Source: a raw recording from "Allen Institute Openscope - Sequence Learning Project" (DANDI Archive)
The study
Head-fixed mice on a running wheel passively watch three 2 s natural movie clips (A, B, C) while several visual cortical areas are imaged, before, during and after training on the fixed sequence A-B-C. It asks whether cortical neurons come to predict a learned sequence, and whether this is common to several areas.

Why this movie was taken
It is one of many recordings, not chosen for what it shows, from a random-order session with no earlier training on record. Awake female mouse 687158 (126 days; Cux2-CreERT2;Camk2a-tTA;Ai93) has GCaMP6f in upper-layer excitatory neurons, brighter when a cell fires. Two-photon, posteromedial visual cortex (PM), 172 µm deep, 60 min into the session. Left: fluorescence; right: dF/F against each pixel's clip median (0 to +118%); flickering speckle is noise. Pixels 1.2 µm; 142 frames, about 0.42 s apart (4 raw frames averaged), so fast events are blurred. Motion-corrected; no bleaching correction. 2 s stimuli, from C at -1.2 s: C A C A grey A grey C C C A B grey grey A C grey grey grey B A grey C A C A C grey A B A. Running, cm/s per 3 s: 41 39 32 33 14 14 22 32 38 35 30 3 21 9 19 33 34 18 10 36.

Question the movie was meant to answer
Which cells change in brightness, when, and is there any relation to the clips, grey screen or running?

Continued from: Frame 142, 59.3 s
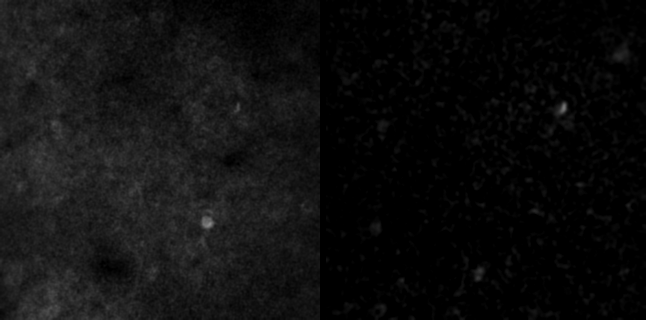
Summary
Upper-layer excitatory neurons in PM fire sparsely. Spikes admit calcium, GCaMP6f brightens, and the signal fades as calcium is cleared. Only a few somata are active at any moment, but the changing set is partly a replay: several cells return at the same moment of the same clip.

The lower-left-edge neuron fires late in all nine Cs (about 1.4–1.8 s after onset, peaking up to 0.5 s later), and once after A (40.8 s). A neighbour 20 µm below fires late in A (2.5, 6.7, 10.5, 20.6, 50.5 s). A soma below and left of the bright neuron rises in eight of ten As, and an upper-right soma about 1 s into most As. Two left-side somata fire late in all three Bs (22.3, 38.3, 58.5 s). A left-of-centre neuron rises in seven of nine Cs, strongly only at 13.5 s.

The resting-bright lower-right neuron does the reverse. It bursts at 7.2, 11.4, 23.1–23.6, 31.1, 36.2 and 42.1 s, with a weaker event at 26.5 s, all within grey, filling its soma and then its dendrites. It skips the grey at 52.8–54.8 s. No burst spreads across the field.

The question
Largely yes for clips and grey. About a quarter of the active somata (12 of 47) follow stimulus identity and time more closely than expected from shuffled presentation labels (p < 0.01 each, where about half a cell is expected by chance). Sparse, well-timed episodes are also what mouse V1 shows for natural movies (PMC8397750). Individual claims stay modest: one minute, three Bs, and variable response size.

The lower-right neuron fires in seven of nine grey presentations and starts no burst in any of 22 clips, a split very unlikely by chance. Delay varies from 0.3 to over 5 s after grey begins. The neuropil is about 2% dimmer in grey than during clips, fitting less network drive, although a little monitor light could contribute.

Running does not recruit the field: the number of active cells does not rise with speed, and the clip cells return at very different speeds. It may modulate single cells. Random order and no training mean prediction is untested.

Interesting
1. A cell that fires when the clips stop. The lower-right neuron bursts in five of six grey stretches, while the neuropil dims. It may be released from inhibition, with locomotion adding drive, since the failed grey fell as running slowed. The association is fairly sure, the mechanism a guess. Test: align many grey periods to running and pupil size, vary grey luminance and duration, and record inhibitory neurons.

2. A slow, centre-bright soma. In this neuron calcium reaches the rim before the centre (7.2, 23.1, 31.1, 36.2 s), and the somatic signal falls with a time constant near 2 s, against about 0.4–0.8 s in four other somata. Its centre is also brightest at rest, suggesting sensor in the nucleus. After viral expression, nuclear GCaMP accompanies poor cell health (PMC4177405), so its bursting may not be typical. The kinetics are sure, their cause moderately so. Test: faster imaging with a nuclear marker, then a nucleus-excluded sensor.

3. Neighbours that divide the clips. Two somata 20 µm apart prefer late C and late A, which argues against one local input driving both. The soma above the lower-right neuron sometimes joins the late-C cell (18.5, 44.2–44.6, 52.6 s, and after A at 40.8 s) but not at 48.4 s, so any shared drive is variable. Fairly sure for the two preferences, low for the co-firing. Test: hundreds of repeats per clip with segmented cells and trial-shuffled correlations.

